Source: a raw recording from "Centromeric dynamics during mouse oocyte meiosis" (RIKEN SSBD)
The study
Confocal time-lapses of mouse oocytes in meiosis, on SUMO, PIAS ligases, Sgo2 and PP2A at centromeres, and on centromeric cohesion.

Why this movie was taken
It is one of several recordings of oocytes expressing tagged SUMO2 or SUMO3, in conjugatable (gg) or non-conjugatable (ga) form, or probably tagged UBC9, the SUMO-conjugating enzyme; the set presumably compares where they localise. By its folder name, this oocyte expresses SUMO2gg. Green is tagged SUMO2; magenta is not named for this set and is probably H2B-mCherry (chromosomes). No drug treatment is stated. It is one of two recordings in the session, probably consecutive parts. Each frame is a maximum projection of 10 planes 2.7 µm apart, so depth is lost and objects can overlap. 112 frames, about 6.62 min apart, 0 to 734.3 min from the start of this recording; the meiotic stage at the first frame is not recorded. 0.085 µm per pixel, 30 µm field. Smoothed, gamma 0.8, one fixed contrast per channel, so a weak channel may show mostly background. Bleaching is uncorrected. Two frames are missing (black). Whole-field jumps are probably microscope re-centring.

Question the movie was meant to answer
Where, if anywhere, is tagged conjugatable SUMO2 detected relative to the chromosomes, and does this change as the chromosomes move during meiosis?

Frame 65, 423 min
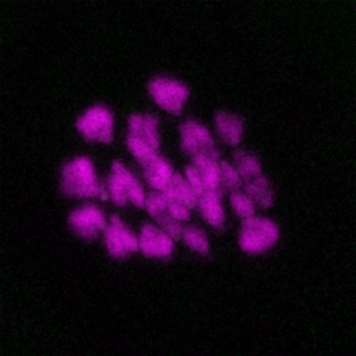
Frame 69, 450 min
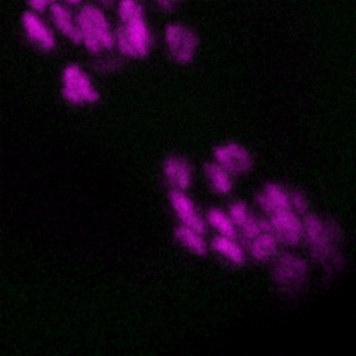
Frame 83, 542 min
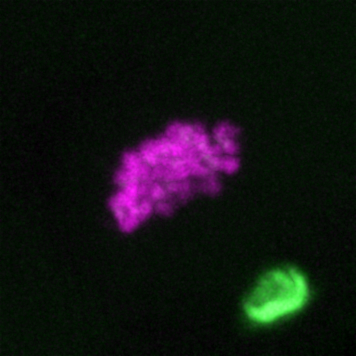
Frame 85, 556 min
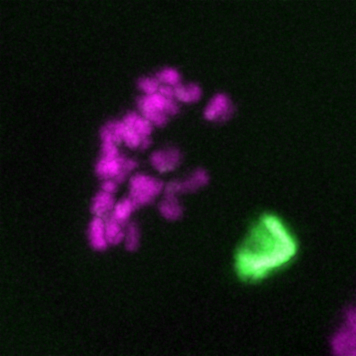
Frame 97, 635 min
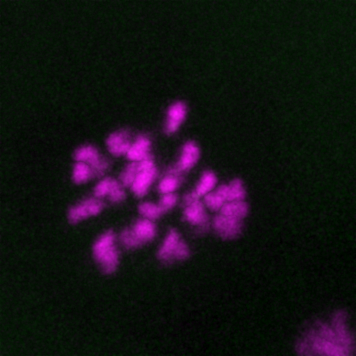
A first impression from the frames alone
Tagged SUMO2 is recruited to chromatin in a pulse after homologue separation, then narrows to foci. Seen: bivalents show almost no SUMO2 for over 400 min, yet the packed set is broadly SUMO2-positive by about 490 to 523 min. The signal resolves into compact foci from 529 to 562 min and is weak by 582 to 595 min. The foci sit at one side or end of dyads, and one is at the apex of a V-shaped dyad. Established: mouse centromeres are at chromosome ends and sisters stay joined there after meiosis I. Inference: SUMO conjugation peaks on pericentromeric chromatin while centromeric cohesin must survive without an interphase. From memory and not checked, the source laboratory has published on a post-anaphase SUMO pathway supporting centromeric cohesion, so this is probably its known result. The stepwise change from coat to foci is what deserves measuring.

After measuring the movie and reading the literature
SUMO2 coats chromosomes after division, then forms spots
In all three mouse egg cells filmed with working SUMO2, this small protein tag built up over the chromosomes to a peak about 45-90 minutes after the first meiotic division, gathered into 11-22 detected spots, and then dimmed to a third or less of its peak.

When homologues separate in meiosis I, mouse oocytes proceed to meiosis II without an interphase, and sister chromatids must stay joined at centromeres. What cannot be settled here comes first: there is no kinetochore marker, no SUMO2ga control and no perturbation, so centromere identity and any role in cohesion are untested.

In 3 of 3 SUMO2gg oocytes that reach this stage, SUMO2 on the retained chromosomes peaks about 45-90 min after separation, then drops to a third or less of peak. In the main movie the SUMO2/chromosome ratio rises from under 0.01 to 0.070, then 0.012 by frame 91. Integrated green rises about 15-fold while magenta, seen through the same maximum projection, rises about 1.4-fold, so neither compaction nor projection makes the pulse. Cytoplasmic green stays high as it falls, so expression or depth does not either.

In the packed telophase set green follows chromatin (correlation about 0.8). As chromosomes spread, 11-22 foci are detected and correlation falls to 0.3-0.5. Foci peak after the coat and outlast it in 3 of 3, but in L22 by one frame, with coat and foci rising together before that. Peaks are already detectable in packed sets, noise inflates the top decile, planes are 2.7 µm apart, and spreading improves resolution. Part, perhaps most (35%), of the narrowing may therefore be unmasking. Foci at one end of a dyad, or at a V apex, are seen on a few isolated dyads; the overall position measure did not support ends.

The pulse is not strictly post-anaphase. L22 bivalents carry SUMO2 early, lose it, and regain a third of the later peak before anaphase; its excess/background then is almost as high as after. L21 has weak pre-anaphase puncta. The last L22 frame still has bright foci.

The one SUMO3ga oocyte shows a faint diffuse telophase excess, up to 0.75 of background, but no coat like the SUMO2gg peaks (1.4-3.3) and 0-3 foci. It is another paralogue, noisy, n = 1: it supports conjugation without proving it.

The source is almost certainly Ding et al. 2018, known here only through citations; its title already names a post-anaphase SUMO pathway for centromeric cohesion. The nearest paper opened, PMC11496499, places SUMO-2/3 on oocyte chromosomes through anaphase I without a telophase time course. The finding is real in these oocytes and very probably the source paper's own starting observation. Only the order, coat then foci, might be unreported; that needs raw stacks with a centromere marker.

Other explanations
1. Compaction or projection of constant signal. Green rises about 15-fold while magenta in the same projection rises about 1.4-fold. About 2%.

2. Depth or rising expression. Ring green does rise (about 2 to 8), but chromatin excess collapses while the ring stays high (frames 91-104). It may add to the height. About 3%.

3. Magenta bleed-through. Similar magenta gives ratios from 0.003 to over 0.06, and foci depart from magenta. Under 1%.

4. Free SUMO held in chromatin. For: SUMO3ga shows a faint diffuse telophase excess (excess/background up to about 0.75 near the same time; ratio 0.05-0.095 against 0.03-0.065 earlier; correlation up to 0.35) and one pre-anaphase ratio spike of 0.22. Against: SUMO2gg peaks are about 1.4-3.3 x background; in frames 88-91, with ga ring 8-13, such a coat would give at least 11-18 units, and 4.6-6.4 were measured; detected foci were 0-3. The control is one oocyte, another paralogue, noisy. About 10%.

5. Foci existed all along and became resolvable on spreading. For: 12-20 peaks are already detected in packed frames; in L22 coat/M rises with foci/M (0.225 to 0.311, frames 101-105) before falling. Against: coat then falls more than foci in 3 of 3 (main to 0.20 vs 0.62 of peak; L21 to 0.16 vs 0.54 by frame 86; L22 to 0.22 vs 0.47 by frame 110). The top decile is biased up by noise (9 of 27 units in L21 frame 86). About 35% that this explains most of the apparent narrowing.

6. Foci are non-centromeric SUMO bodies or chromatin overlaps. Extrachromosomal bodies occur (L22 frame 1; SUMO2gg_2 frames 7, 10), and foci are magenta-bright, but 77-100% lie inside chromatin. About 17%.

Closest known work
Nearest opened: PMC11496499 (passages). Fixed mouse oocytes; endogenous SUMO-2/3 on chromosomes at pre-MI, MI, AI and MII, not in the midzone at AI. Same: SUMO2/3 on anaphase I chromosomes. Differs: no telophase time course or foci, and it reports chromosomal SUMO before anaphase, as L22 does.
- Ding et al. 2018 (not opened; citation seen): probably this very data; same stage and centromere idea.
- PMC12436617 (passages): summarises Ding; SUMO-mediated maintenance is insufficient against constitutively active separase.
- PMC9194678 (passages): SUMO at pericentromeric heterochromatin in growing and GV oocytes; gathers around chromosomes on meiotic resumption.
- PMC10172491 (passages): review of SUMO at centromeres; no oocyte telophase data in the passages returned.
- PMC8445599 (abstract only): transient SUMO-2 modification of RepoMan in late telophase of mitosis.
- PMC6679583 (abstract only): SUMO in C. elegans oocyte chromosome segregation.
Left as possibly new beyond the opened papers: only the timed order of coat, then foci.

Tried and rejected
- Whole-mask signal without excluding the midzone: contaminated from frame 83; replaced by a check.
- Green/magenta ratio as the only control measure: in SUMO3ga the patchy background makes it swing from -0.1 to +0.22, so excess/background, correlation and foci number were added.
- Excess/background as the only pulse measure: fails to separate stages in L22.
- Mask-edge distance as a test of dyad ends: foci were deeper than chromatin on average; not support for ends.
- Second-part movies: intact nucleus to prometaphase I, apparently preceding the '_1_' movies.

